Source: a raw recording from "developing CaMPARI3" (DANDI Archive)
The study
CaMPARI is a fluorescent calcium sensor that violet light converts permanently from green to red while calcium is high. Its fluorescence also dims reversibly on binding calcium, the opposite sign to GCaMP. The authors expressed CaMPARI1 and candidate variants in mice with viral vectors and compared them by two-photon imaging of visual cortex.

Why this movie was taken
It is one of many recordings collected for that comparison. Mouse C10 (P60) expresses CaMPARI1 after local AAV injection; primary visual cortex, 100 µm deep by the recording's name, 950 nm excitation, recorded after photoconversion. Whether stimuli were shown is not stated. Left: fluorescence (channel not stated), where a calcium rise darkens. Right: the same area, fall below each pixel's 85th percentile in the clip, in noise units, where a calcium rise brightens. The clip lasts 39.73 s: 150 frames, about 0.27 s apart, each averaging 8 raw frames, smoothed in time and space. It was placed using the authors' traces to include their clearest local dip, so it is not random. Motion and bleaching are uncorrected; noise, tissue movement, stray light or vessel shadows can also show on the right. Scale not recorded; orientation uncertain.

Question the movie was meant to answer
Does CaMPARI1 fluorescence change over time in this field, and if so where, when and for how long?

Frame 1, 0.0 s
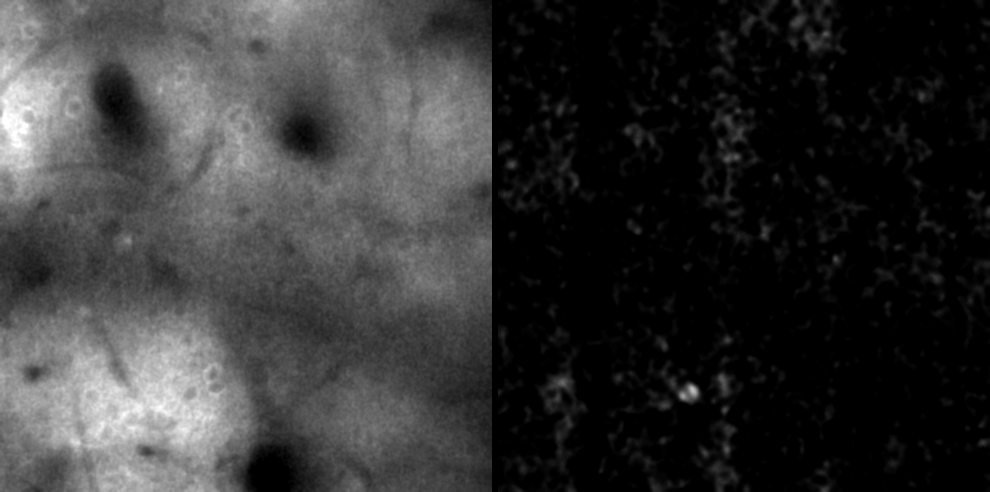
Neurons in superficial visual cortex, near the layer 1–2/3 border if the 100 µm depth holds, are expressing CaMPARI1 from an AAV. Most of the signal comes from densely packed axons and dendrites, which form a diffuse glow. A few cell bodies stand out as small rings with dark centres, as expected for a sensor kept out of the nucleus. Blood vessels carry no sensor and absorb light, so they probably account for the dark blobs and thin dark lines; uneven infection or overlying vessels could explain the patchy brightness.

When a neuron fires, voltage-gated channels admit calcium, which binds the sensor's calmodulin and dims its fluorescence; pumps and exchangers then clear the calcium and brightness returns. Photoconversion is already over, so the clip tests only this reversible dimming.

Most of the tissue shows no organised dip now: the close-up holds only faint mottling without cell shapes, and the column-like banding elsewhere suggests noise or stray light. One compact, soma-sized spot stands out, in the bright lower patch beside the large vessel, where a ring-shaped cell lies. That neuron may already hold raised calcium as the clip opens, but a single frame cannot exclude tissue movement; a recovery confined to this cell would support calcium.

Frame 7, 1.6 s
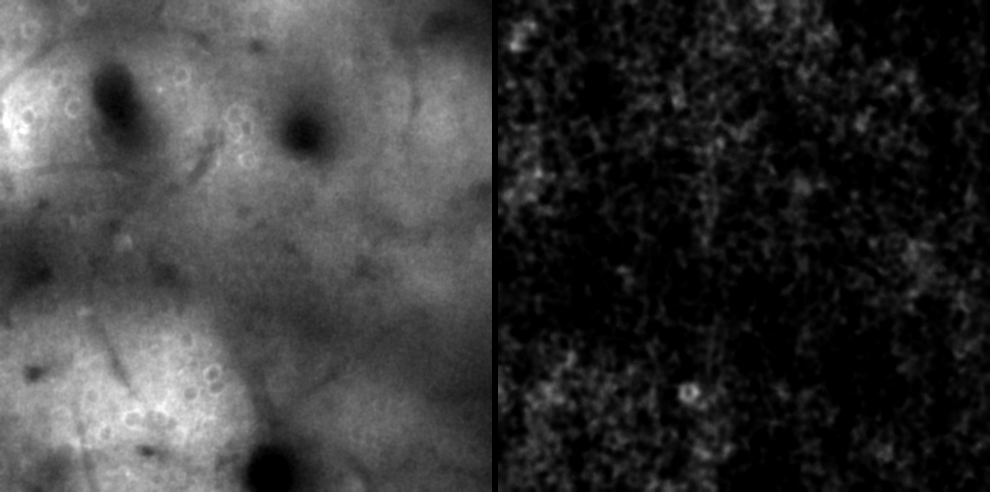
The neuron in the bright lower patch still seems to hold raised calcium. Its dip eases from about 9% to 6% below the neighbouring tissue, and it has changed from a nearly filled spot to a ring around a dark centre. That ring matches the cell's sensor-filled cytoplasm around its nucleus. Sideways movement should instead leave a crescent and affect neighbouring ring-shaped cells, which show no comparable dip. Calcium is therefore the better reading, and because quiet cell rings keep their contrast, a focus shift is unlikely. Lasting over 1.6 s, the dip probably reflects repeated spikes or slow calcium unbinding and clearance rather than one brief spike.

From about 0.5 s, weaker dimming also spreads gradually through the neuropil, mainly in the bright patches. Shared synaptic and axonal activity could lower the sensor's fluorescence there. The tissue neither shifts nor blurs, so the main alternatives are a change in light level or more absorbing blood rather than movement. A small dip growing at a ring-shaped cell in the upper corner is another candidate neuron, still unconfirmed.

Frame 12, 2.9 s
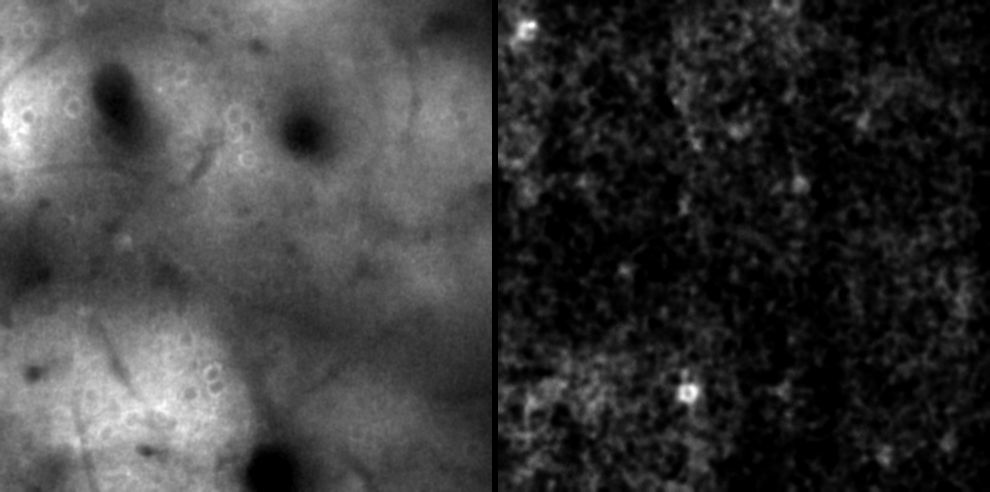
The neuron in the bright lower patch is probably taking in more calcium rather than just clearing an earlier load. Its ring of dimming stays nearly steady until about 2.1 s, then strengthens through 2.9 s while its centre remains weaker. Slow unbinding alone would not deepen the dip, so renewed spiking is the likelier cause, with new calcium entry outpacing extrusion. Temporal smoothing blurs when it began.

The candidate in the upper corner now looks more like a second active cell: its dip grows steadily and lies over one clear ring-shaped soma, with a weaker extension beside it. Its rise overlaps the first neuron's, which could mean shared input, but one overlap cannot show that. Two fainter soma-sized spots grow over the same seconds, one below the central dark vessel and one in the sensor-poor strip between the bright patches. Neither has a clear cell to match, so out-of-focus somata are possible.

Neuropil dimming strengthens modestly in the bright patches. Network activity, blood absorption and changing light all remain possible. None of these sources has recovered yet, leaving reversibility untested.

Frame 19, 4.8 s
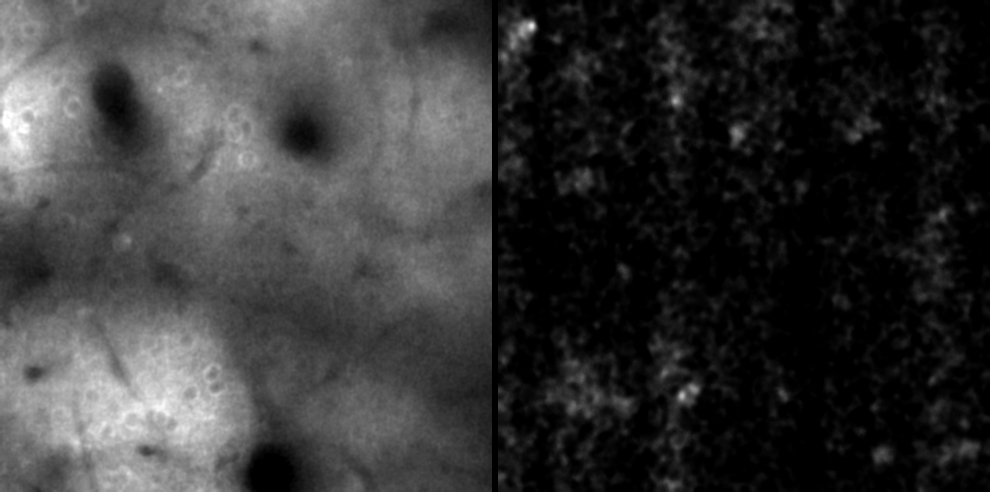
The neuron in the bright lower patch now appears to be clearing its calcium, the first sign of reversibility in this clip. Its dip deepens to a peak of about 11% around 3.5–3.7 s, when even the centre fills in, probably through smoothing and cytoplasm above or below the nucleus. It then falls to about half by 4.8 s, leaving a faint, broken ring. Calcium entry has probably slowed as spiking eased, so pumps and exchangers can lower calcium and the sensor can release it. CaMPARI1 is known for slow calcium unbinding (PMC6202339), which may stretch both this recovery and the earlier plateau.

The upper-corner cell has not begun to recover: against its surroundings its dip stays near 6%, so the two cells do not share one time course. The spot below the central vessel follows the first neuron instead, peaking near 3.7 s and losing almost half of its dip by 4.8 s.

Neuropil dimming also fades across the field from about 4.3 s, which makes every source look weaker. The lower neuron's local recovery exceeds that shared change, and quiet cell rings keep their contrast, so calcium remains the better reading.

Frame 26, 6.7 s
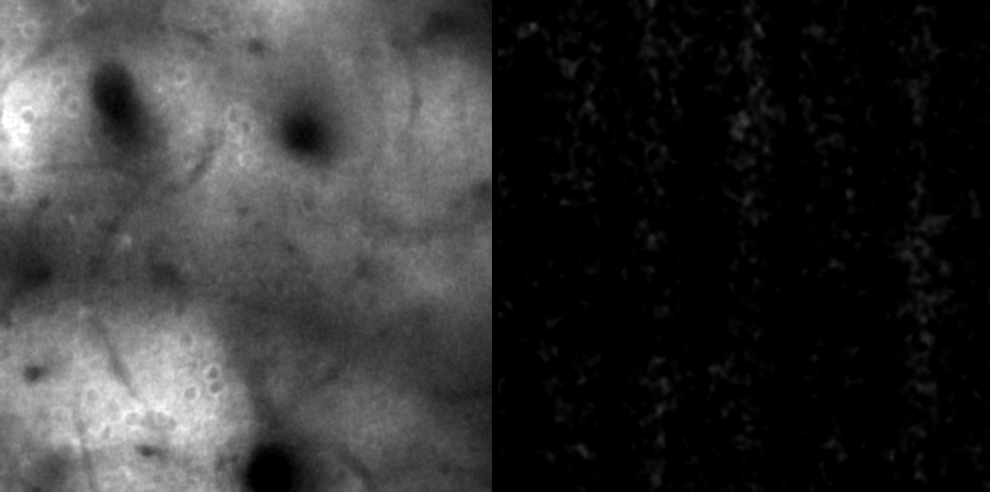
The neuron in the bright lower patch has now probably returned close to its resting calcium level. Its last broken ring fades by 5.3 s; a dip of about 3% against neighbouring tissue remains at 5.9 s and is almost gone by 6.7 s, roughly 3 s after its peak. Bleaching or photoconversion would not reverse, so this recovery fits pumps and exchangers lowering calcium and the sensor releasing it, with no sign of renewed spiking.

The upper-corner cell recovers later, beginning only after 5.3 s and still holding about half of its dip at 6.7 s. Its calcium entry may have lasted longer or its clearance been slower; a cell difference fits better than a light change alone.

Neuropil dimming in the lower patch also fades, mostly by 5.9 s, as does a spot near the lower corner. Waning network activity could do this, as could a field-wide rise in light level or less absorbing blood. What remains is mainly column-like banding crossing tissue boundaries, probably not neural. Quiet here means near each pixel's bright reference, not calcium-free.

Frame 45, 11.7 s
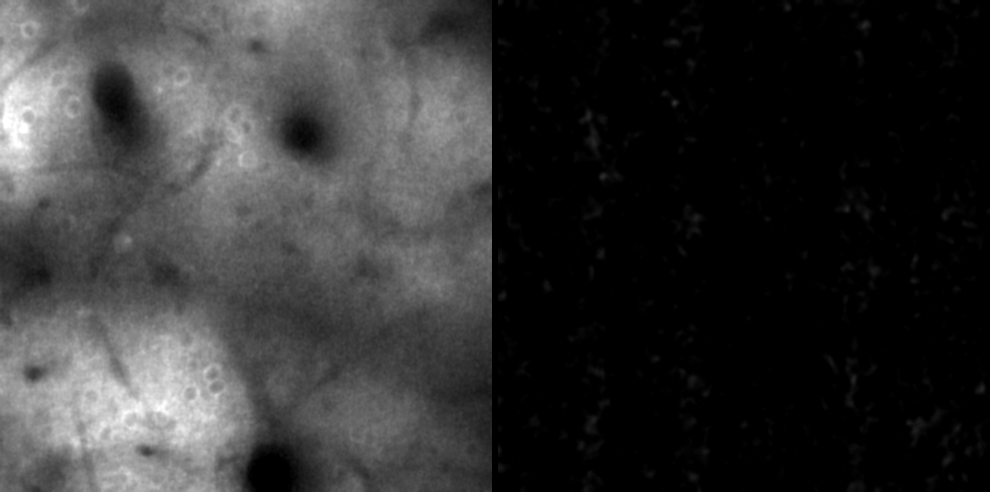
Both neurons now appear to be at rest, with clearance finished and little sign of new calcium entry. The upper-corner cell is the last to recover: a shrinking core of dimming persists at 8.3 s and is lost by 9.1 s, about 3 s after the lower neuron's dip disappeared. That extends the difference between them and supports longer calcium entry or slower clearance in this cell, since a field-wide light change would end in both together.

The lower neuron stays quiet throughout, so its earlier dip looks like one bounded episode of activity followed by several seconds with no detectable firing. Isolated spikes could still go unseen, because this sensor's dimming may be too small to rise above the noise.

Neuropil holds no organised dimming. The banding fades by 8.3 s and returns faintly at 11.7 s in shifted positions, confirming that it does not follow tissue. A speck smaller than a soma, beside the lower patch, lingers faintly from about 8.3 to 10.9 s; it could be a neurite, but noise is equally plausible.

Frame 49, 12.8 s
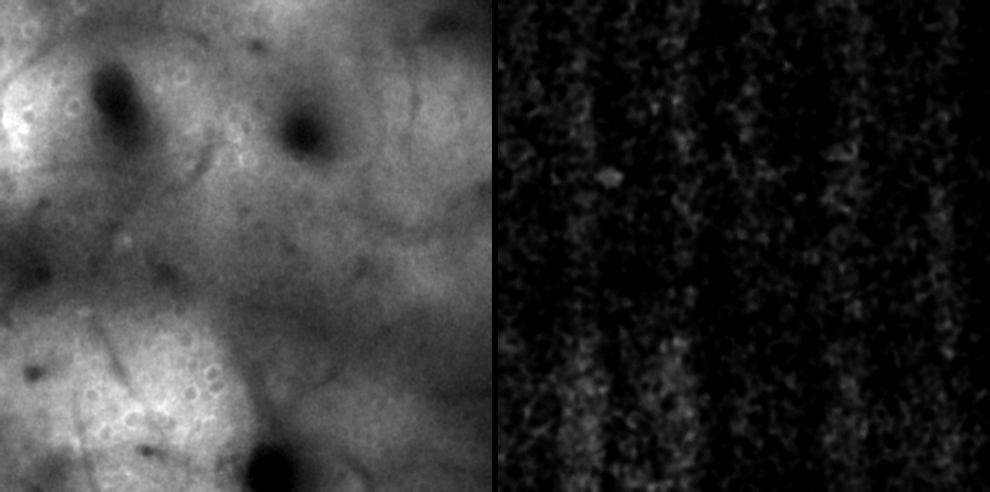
A third neuron is probably starting to take up calcium, below the elongated vessel in the upper part of the field. Its dip is barely detectable at 11.7 s, then strengthens in each frame and widens into a compact, soma-sized patch by 12.8 s. No clear ring-shaped cell marks this place, so the source could be a soma slightly out of focus or a cluster of processes. A thin vessel runs close by but keeps its position. Steady growth at one fixed point argues against noise; a later return to baseline would strengthen the calcium reading.

Brightness also falls across the whole field from about 12 s, roughly 12 s after the clip's first such fall. The column-like bands look stronger only because the fall lifts them into view: they drift across the tissue at nearly constant strength whether the field is bright or dim. They are therefore separate from the fall and do not argue against activity. Synaptic and axonal calcium entering the neuropil together could cause it, as could more absorbing blood or less excitation; cell rings do not blur, so focus is unlikely. The lower neuron does not stand out from this background, giving no sign of renewed firing. A faint patch beside the central vessel is too weak to assign.

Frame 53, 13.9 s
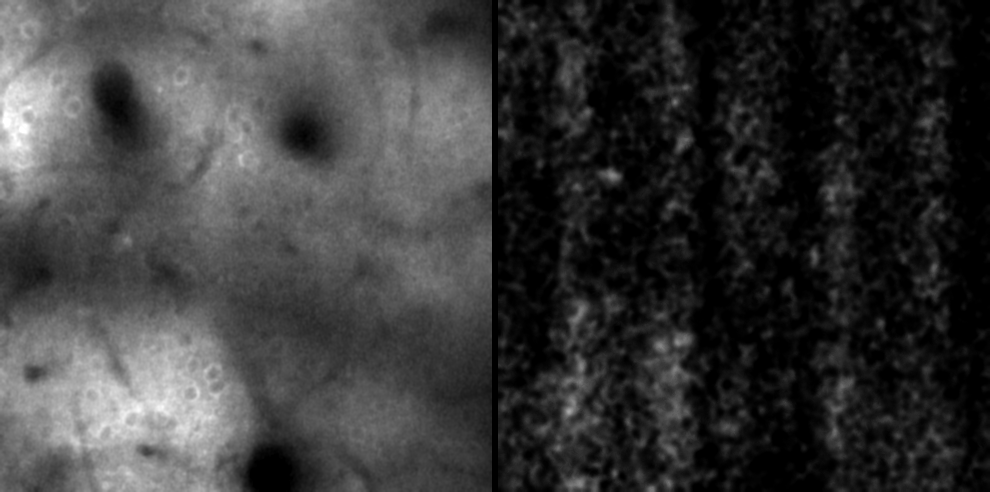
The third candidate below the elongated vessel still appears to hold raised calcium, though its uptake has stopped spreading. Its dip stays at one fixed point for the whole second, contracting from a soma-sized patch to a smaller core while deepening slightly to about 7% below the neighbouring tissue. Continued calcium entry probably balances or slightly exceeds extrusion there; recovery is still untested.

Dimming keeps building across the neuropil, looking strongest in the bright lower patch. The loss is close to 3–4% of the brightness in sensor-rich and sensor-poor tissue alike, so it scales with the sensor's own fluorescence rather than adding or removing stray light. Synaptic and axonal calcium, more absorbing blood, or weaker excitation would each do this. The straight bands are a weaker, drifting imaging pattern laid over it.

Two adjacent spots near the upper margin of the lower patch become distinct from about 13.3 s. One covers a ring-shaped cell and reaches about 5% against its surroundings, so a fourth neuron is probably taking up calcium there; its neighbour matches no clear cell. The first two neurons show no distinct renewed dip.

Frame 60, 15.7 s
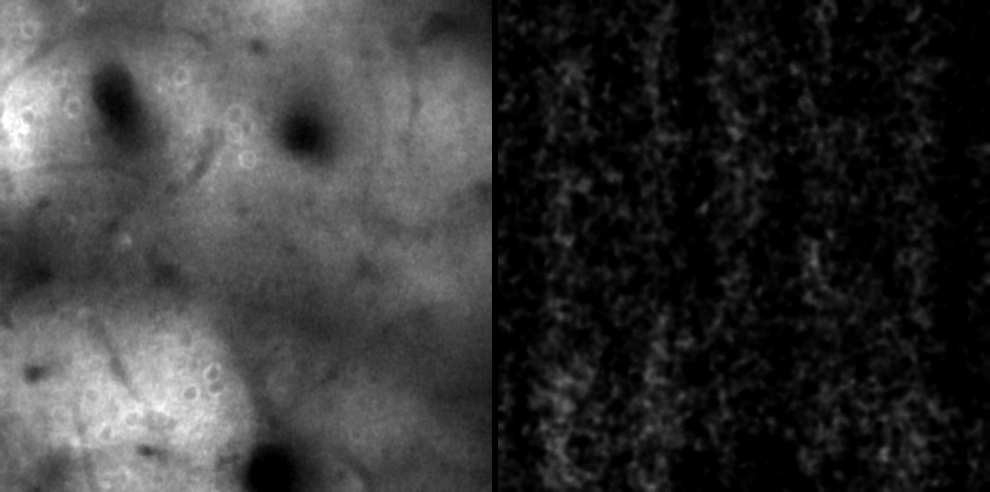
The third candidate below the elongated vessel has probably begun to clear its calcium, giving the start of a return that earlier notes lacked. Its core looks nearly lost in the field-wide dimming by 14.9 s, but against the tissue beside it the dip eases more slowly, from about 7% near 13.9 s to 5% by 15.5 s. Calcium entry has probably slowed, with gradual extrusion or slow release by the sensor holding back the recovery. The fixed position still favours a cell or its processes over drifting bands.

The two adjacent spots at the upper margin of the lower patch also fade slowly. They stay fixed while the band around them shifts sideways, so they belong to tissue. The one over a ring-shaped cell keeps about two thirds of its dip at 15.5 s, as expected for a neuron only part of the way through clearance.

Neuropil dimming wanes widely, by about 1% of the field's brightness since 13.9 s. Falling synaptic calcium, less absorbing blood and a light change all fit. A faint elongated spot well below the central vessel becomes slightly clearer after 15.2 s; neurite or noise remains open.

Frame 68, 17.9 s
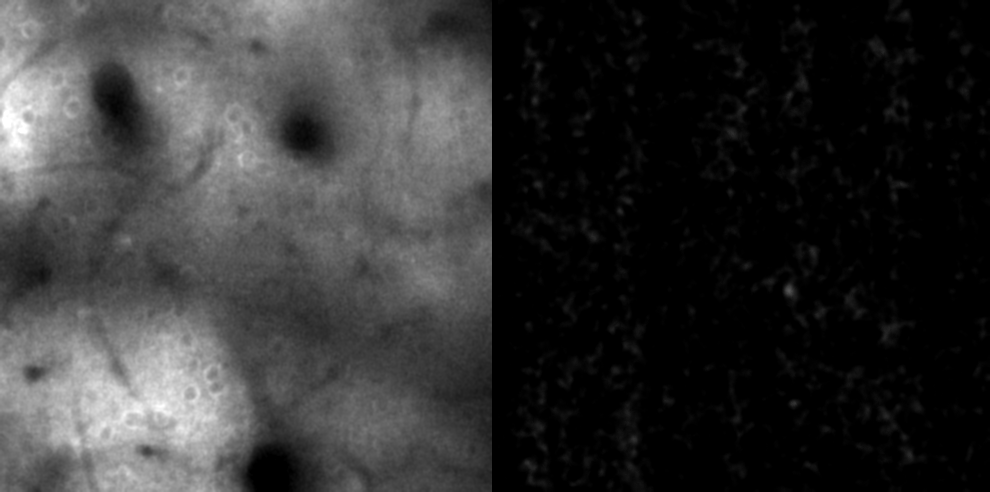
Neuropil across the field is returning to its bright reference level: dimming is still plain at 16.0 s, falls quickly by 16.8 s and is nearly gone by 17.9 s. The whole fall has lasted about 5 s, similar to the one that opened the clip. Falling synaptic calcium would fit, as would clearing of absorbing blood or returning light; the straight traces that survive are the steady drifting bands and do not decide between them. The third candidate below the elongated vessel completes its slow recovery over the same seconds, from about 3% at 16 s to baseline near 18 s. The first two neurons show no distinct renewed dip.

Some small sources follow their own course. The elongated spot well below the central vessel holds to about 16.5 s and then fades with the background, leaving neurite or noise unresolved. Beside it, a compact speck smaller than a soma emerges around 17.1 s and is clear at 17.6 and 17.9 s while its surroundings brighten. That opposite change makes local calcium entry into a dendrite or bouton plausible, though smoothed noise could also persist this briefly.

A faint patch appears at 16.5–17.1 s among the ring-shaped cells beside the central vessel, then breaks up; weak firing or noise could explain it.

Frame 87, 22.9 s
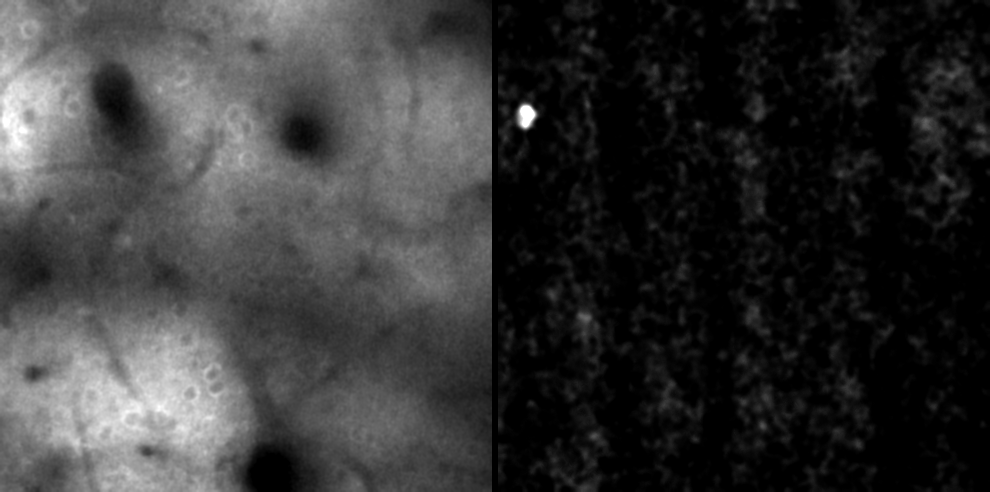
A neuron in the brightest patch, beyond the elongated vessel, has probably begun a strong burst of firing, and its dip is the sharpest of this interval. Dimming is about 5% at 22.1 s and 15% by 22.9 s, filling the outline of a ring-shaped cell while neighbouring cells stay quiet. That steep, confined onset fits rapid calcium entry far better than a field-wide light or focus change; recovery is still to be tested.

The first neuron in the lower patch probably fires again, more weakly. A dip returns at the same soma from about 20 s, reaches about 4% near 21 s and is gone by 22.5 s, a little over a third of its opening depth. A small patch beside it dims at the same time, perhaps a neighbouring process.

Another probable soma, cut by the upper edge of the field, runs a fuller course: its dip appears by 19.5 s, peaks near 20.3 s at about 8%, weakens to a partial ring by 21.3 s and is mostly gone by 22.9 s. A smaller dip near the lower margin, clear at 19.2–20.3 s, lies on a thin vessel, so vessel change competes with calcium.

The compact speck is lost by 18.7 s. Weak neuropil dimming returns from about 20 s and strengthens most in the patch opposite the active neuron, where its cause is unresolved.

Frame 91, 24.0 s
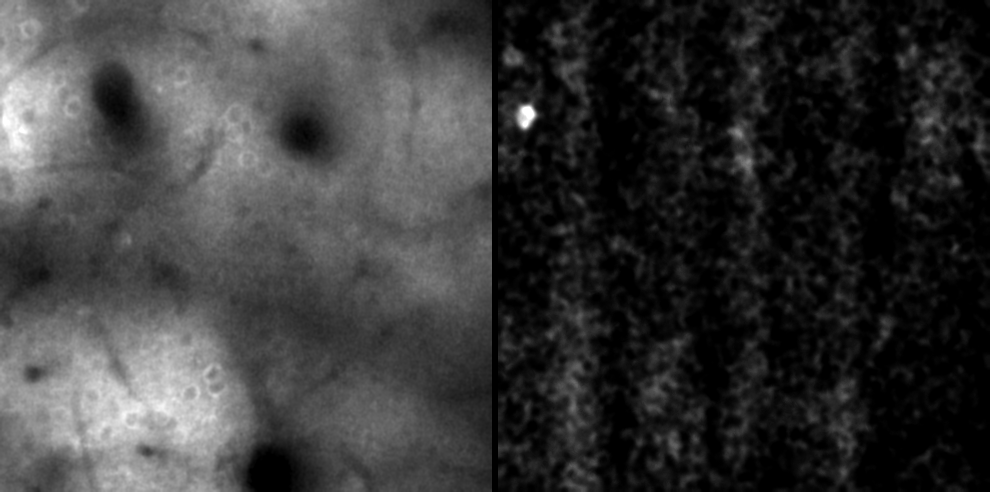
The strongly active neuron beyond the elongated vessel still holds high calcium but is already clearing it. Its dip peaks near 23.2 s at about 15% below the neighbouring tissue, then eases to about 11% by 24.0 s as the patch shrinks at its edge. Calcium entry has probably slowed enough for extrusion to gain ground. More than a second near this level suggests sustained spiking or slow sensor release; full recovery is still untested.

A faint, soma-sized patch emerges nearby from about 23.5 s and reaches about 4%, and an elongated one strengthens among the ring-shaped cells beside the central vessel. Both could be weakly active cells, although the second lies in a band.

Neuropil dimming builds across the field again, about 12 s after the previous fall and nearly 24 s after the first. Such regular timing would suit a repeated sensory stimulus driving shared synaptic and axonal calcium, but a blood-volume response or a timed change in light could keep the same rhythm. A small spot in the lower patch, beside a thin vessel, merges into a band by 24.0 s and stays unassigned.

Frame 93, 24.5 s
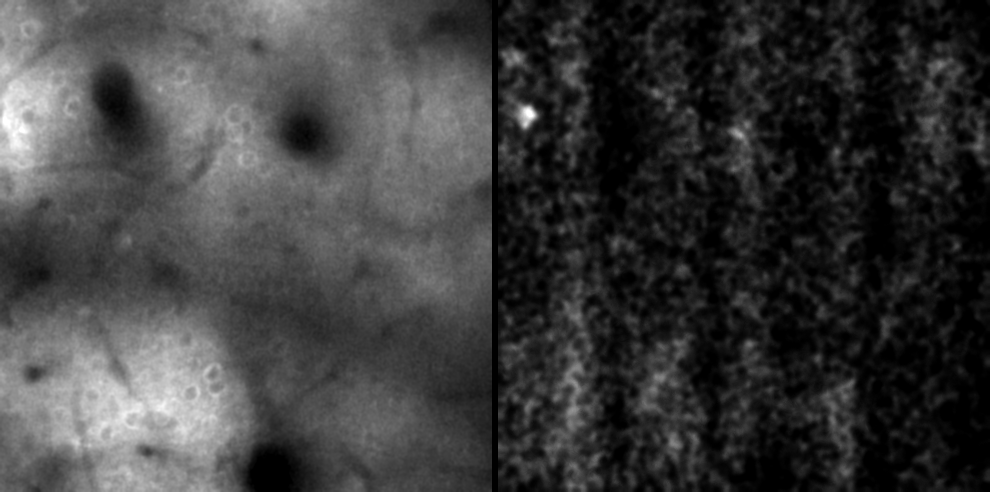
The strongly active neuron beyond the elongated vessel is now clearing its calcium steadily. Its dip shrinks at 24.3 s, and by 24.5 s it is a smaller, less intense and irregular core, about half of its peak depth though still the strongest in the field. Spiking has probably eased enough for pumps and exchangers to outpace entry. Dimming in the surrounding tissue rises over the same half second, so this local recovery runs against the background, which argues against a field-wide light change as its cause. Return to baseline is still to be seen.

The elongated patch among the ring-shaped cells beside the central vessel contracts toward one end as its band fades there. The remaining spot could be a weakly active cell, while the rest was probably banding. The faint patch near the active neuron persists without strengthening much.

Dimming grows across the lower patch and fills the gaps between bands, and it covers sensor-poor tissue too. All the light there still comes mostly from the sensor in out-of-focus processes, so this spread does not exclude neuropil calcium; blood absorption or a light change would look the same.

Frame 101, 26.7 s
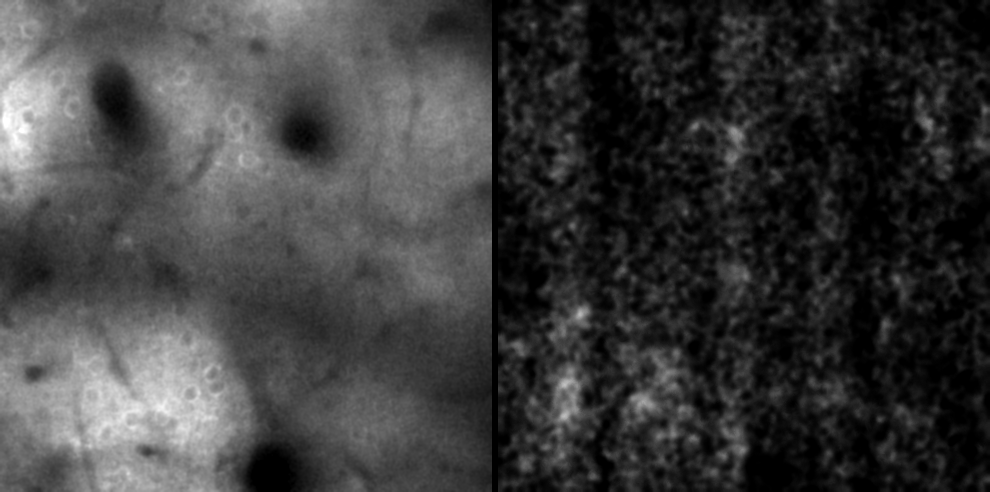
The strongly active neuron beyond the elongated vessel has now completed the recovery that was still untested, so its sensor dimmed and brightened again within about 4 s. Its dip remains intense but smaller at 24.8 s, drops steeply by 25.3 s and is lost by 26.4 s, while the lower patch stays dimmed. Firing probably stopped and extrusion returned calcium near rest, letting the sensor release it. The faint patch nearby fades over the same period, too weakly to assign.

A dip among the ring-shaped cells beside the central vessel outlasts its band and strengthens again by 26.4 s, making one or more weakly active cells likelier there.

In the lower patch, the straight bands break into compact patches. One at the upper margin sharpens from 25.3 s, and another grows beside a thin vessel; local neurite calcium or vessel movement could produce these. A faint, soma-sized patch below the central vessel, seen only from 26.4 s, matches no clear cell.

